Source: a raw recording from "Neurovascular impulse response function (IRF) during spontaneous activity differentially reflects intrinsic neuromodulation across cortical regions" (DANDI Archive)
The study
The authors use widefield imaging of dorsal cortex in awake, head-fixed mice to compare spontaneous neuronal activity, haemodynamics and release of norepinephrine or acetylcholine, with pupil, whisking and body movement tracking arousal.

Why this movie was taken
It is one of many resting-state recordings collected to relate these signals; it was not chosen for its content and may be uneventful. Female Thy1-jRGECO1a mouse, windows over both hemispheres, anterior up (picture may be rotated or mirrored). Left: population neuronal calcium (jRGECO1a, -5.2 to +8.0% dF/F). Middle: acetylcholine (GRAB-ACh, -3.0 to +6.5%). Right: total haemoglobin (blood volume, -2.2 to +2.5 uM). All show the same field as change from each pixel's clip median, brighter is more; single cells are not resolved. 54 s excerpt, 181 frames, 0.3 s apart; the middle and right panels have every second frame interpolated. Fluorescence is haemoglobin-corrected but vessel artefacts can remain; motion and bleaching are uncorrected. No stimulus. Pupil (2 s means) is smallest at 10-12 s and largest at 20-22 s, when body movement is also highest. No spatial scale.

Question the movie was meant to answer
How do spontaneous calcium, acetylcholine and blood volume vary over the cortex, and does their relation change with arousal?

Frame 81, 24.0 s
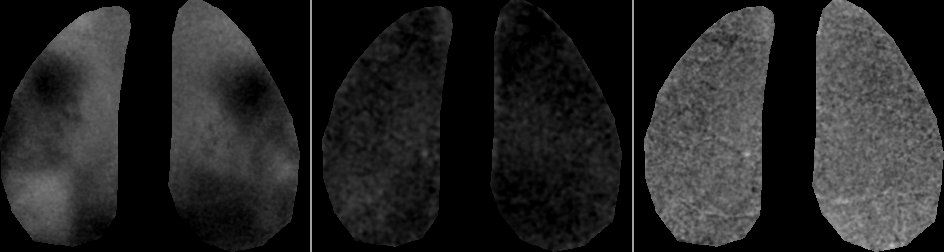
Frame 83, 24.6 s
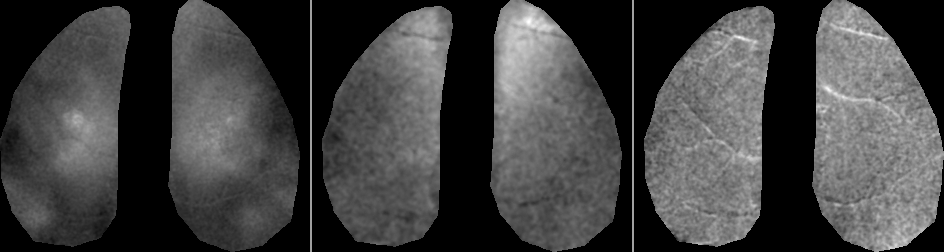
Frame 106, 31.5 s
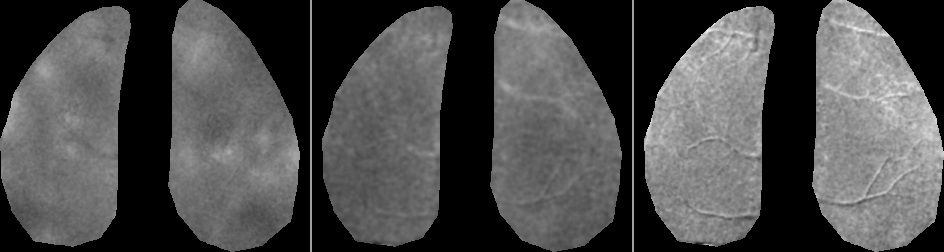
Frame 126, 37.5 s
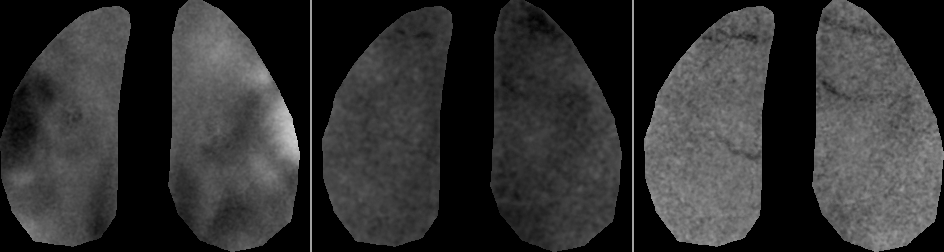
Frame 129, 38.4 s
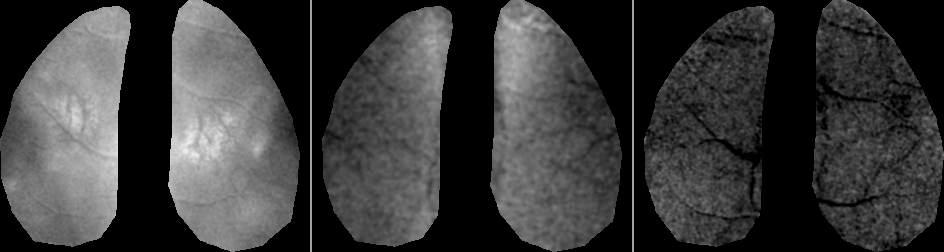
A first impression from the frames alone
Acetylcholine map briefly takes the lateral layout of calcium while frontal cortex is low. Seen: at 30.6 s, a measured acetylcholine frame, the sensor is faintly higher in lateral cortex on both sides and lowest frontally; calcium is high laterally and low posteriorly, and blood volume is almost uniform. Faint posterolateral acetylcholine patches near active calcium areas may also occur at 20.4 and 49.8 s, though blood volume is changing at 20.4 s. Known: different basal forebrain cholinergic neurons project to different cortical regions. Inference: release may sometimes be region-specific and follow local activity, rather than being one frontally weighted signal. Spectral crosstalk from jRGECO1a is a serious alternative.

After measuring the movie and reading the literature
Acetylcholine signal echoes calcium, perhaps by optical leak
The frame that looked like acetylcholine at the sides of the cortex is mostly low signal elsewhere, and the weaker same-moment echo of calcium, seen in all six movies including one with a norepinephrine sensor, is more likely optical leak than local release, although the control that would decide was not available.

The deciding control, the same analysis with a mutant sensor, could not be run, so what follows separates what is seen from what is inferred.

The first reader saw acetylcholine take calcium's lateral layout at 30.6 s. The frame is a measured one and its lateral-over-medial contrast is the largest of 91. But lateral acetylcholine is ordinary, at its 78th percentile and similar in neighbouring frames; frontal and posterior cortex are low. Lateral calcium is average, posterior calcium in its lowest 1%. Calcium resemblance is modest (r 0.42, rank 34 of 91), and blood volume resembles the sensor map as well (r 0.45). Of the other moments named, 49.8 s is a good match and 20.4 s is not.

The largest part of the lateral excess is the low phase of the dominant frontal pattern, which carries 83% of sensor variance. Smaller calcium-locked and haemoglobin-locked parts leave only ordinary scatter. Subtracting calcium leak alone does not abolish the pattern.

The calcium-locked part is general. With frontal pattern and haemoglobin removed, sensor and calcium maps match above a time-shifted null in 6 of 6 movies, including one with a norepinephrine sensor. In single frames it beats 95% of mismatched maps in 73 of 91 here and 29-63 of 91 elsewhere. It peaks at zero lag in 6 of 6.

Zero lag and presence with another sensor suggest optical leak. A technical paper with the same indicators gives 3-9% leak of jRGECO1a into the 470 nm channel, left uncorrected. That this explains the present data is inferred, at about 60%.

Several measurements do not fit leak alone. Slopes of 0.055-0.153 all exceed the 5% at which that paper saw overcorrection, and three of six exceed 9%. The slope falls in high-signal frames in four of six movies and rises in one, whereas fixed leak should be constant. It varies from front to back. Two of five acetylcholine movies have extra signal 0.6-0.9 s after calcium, and the norepinephrine movie a deficit. Linearity holds in the main movie but not in all. Uneven expression, haemoglobin-correction error and arousal transients may explain these; so may a little true local acetylcholine. The haemoglobin term is strong in all five acetylcholine movies, and in frame 103 adds more than calcium.

The source paper could not be read; its record says mutant-sensor mice exist. Until the regression is repeated there, acetylcholine maps that mirror calcium in this dataset are not evidence of local release, nor has release been ruled out.

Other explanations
Imperfect haemoglobin correction: probable contributor. For: Hb coefficients of 0.56-0.97 %/uM in 5 of 5 ACh movies (frame differences); at f103 frontal axis + Hb gives R2 0.89, frontal axis + calcium 0.81, all three 0.91, so at that frame Hb explains more than calcium. Against as sole cause: total Hb follows calcium by roughly 0.6-1.5 s, the calcium term is at zero lag with Hb in the model, and the NE movie keeps it with Hb coefficient 0.002. HbO and HbR were not available separately.
True local ACh following local activity: about 20% for a material part. For: state-dependent slope, slopes above the leak range, late extra signal in 2 of 5 ACh movies. Against: zero-lag peak in 6 of 6; the term is also seen with an NE sensor (1 of 1 movie, one mouse; local NE or leak could both do that). A response faster than 0.3 s cannot be told from leak at this sampling.
Flavoprotein autofluorescence: possible small part; expected to lag (general knowledge), not tested.
Noise shared by the corrected channels at pixel scale: against, since the slope is near 0 at 2-4 px and largest at 8 px and above in 6 of 6. Calcium noise also dilutes fine-scale slopes, so the scale test does not separate leak from ACh. Large-scale shared correction error stays possible.
Chance: rejected for the general effect.

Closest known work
PMC11177117 (nearest; passages and Appendix C opened). Same: widefield jRGECO1a + GRAB-ACh3.0 with Hb channels in awake mice; 3-9% jRGECO1a leak at 470 nm, not corrected; warns it varies in time and space and may rise with low GRAB expression or low ACh; recommends EGFP or mutant-sensor controls. Differs: it judges leak minimal, saw overcorrection at 5-10%, and attributes most ACh-calcium correlation to physiology. Left as new: only the per-movie slopes, lag shape and state dependence measured here, in six 54 s excerpts.
PMC10238096 (passages opened): cholinergic and noradrenergic axons share a broad state signal across dorsal cortex with some heterogeneity; it images axons, not ACh against local calcium.
PMC13251989 (passages opened): GRAB-ACh photometry tracks arousal across areas, with regional differences for sound; not maps.
Lohani et al. 2022, PMC10661869 (could not be opened; title only): heterogeneous coordination of cholinergic and neocortical activity. A lead.
PMC7758062 (not opened; abstract): regional cholinergic projections; anatomy.

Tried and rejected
Not runnable: mutant-sensor control, separate HbO/HbR, raw 470 and 565 nm brightness, lags under 0.3 s.
Could processing or excerpting have produced it? Interpolation: no, f103 is measured and only measured frames were used. Clipping: about 0.2% of pixels per limit. Median subtraction and smoothing are done per pixel or per channel and do not by themselves create matched-time correlation (reasoning; time-shifted maps go through the same steps and give none). The authors' Hb correction is applied to both channels and could produce part of it; not excluded. Picking one frame of 91 did inflate the lateral impression.
Leak alone as cause of f103: rejected. With 3%, 9% or 14% of calcium subtracted, lateral-medial stays 0.88, 0.78, 0.70, within the top two frames.
Frontal axis overfitted to f103: leave-out axis correlates 0.9998.
Lateral-minus-frontal ACh as a marker of local release: it is nearly the inverse of frontal ACh (r -0.92) and unrelated to the same calcium contrast (r 0.02); lateral-minus-posterior does correlate (r 0.61) and lateral-minus-medial r 0.80.
Leftover lateral-medial ACh at f103: z 0.36.
My earlier wording that the lag shape copies calcium's autocorrelation everywhere was too wide: no excess or deficit is detected in the main movie and 745; 747 has a deficit at -0.3 s; 728, 754 and the NE movie depart at 0.6-0.9 s, and 728 also at 0.3 s.

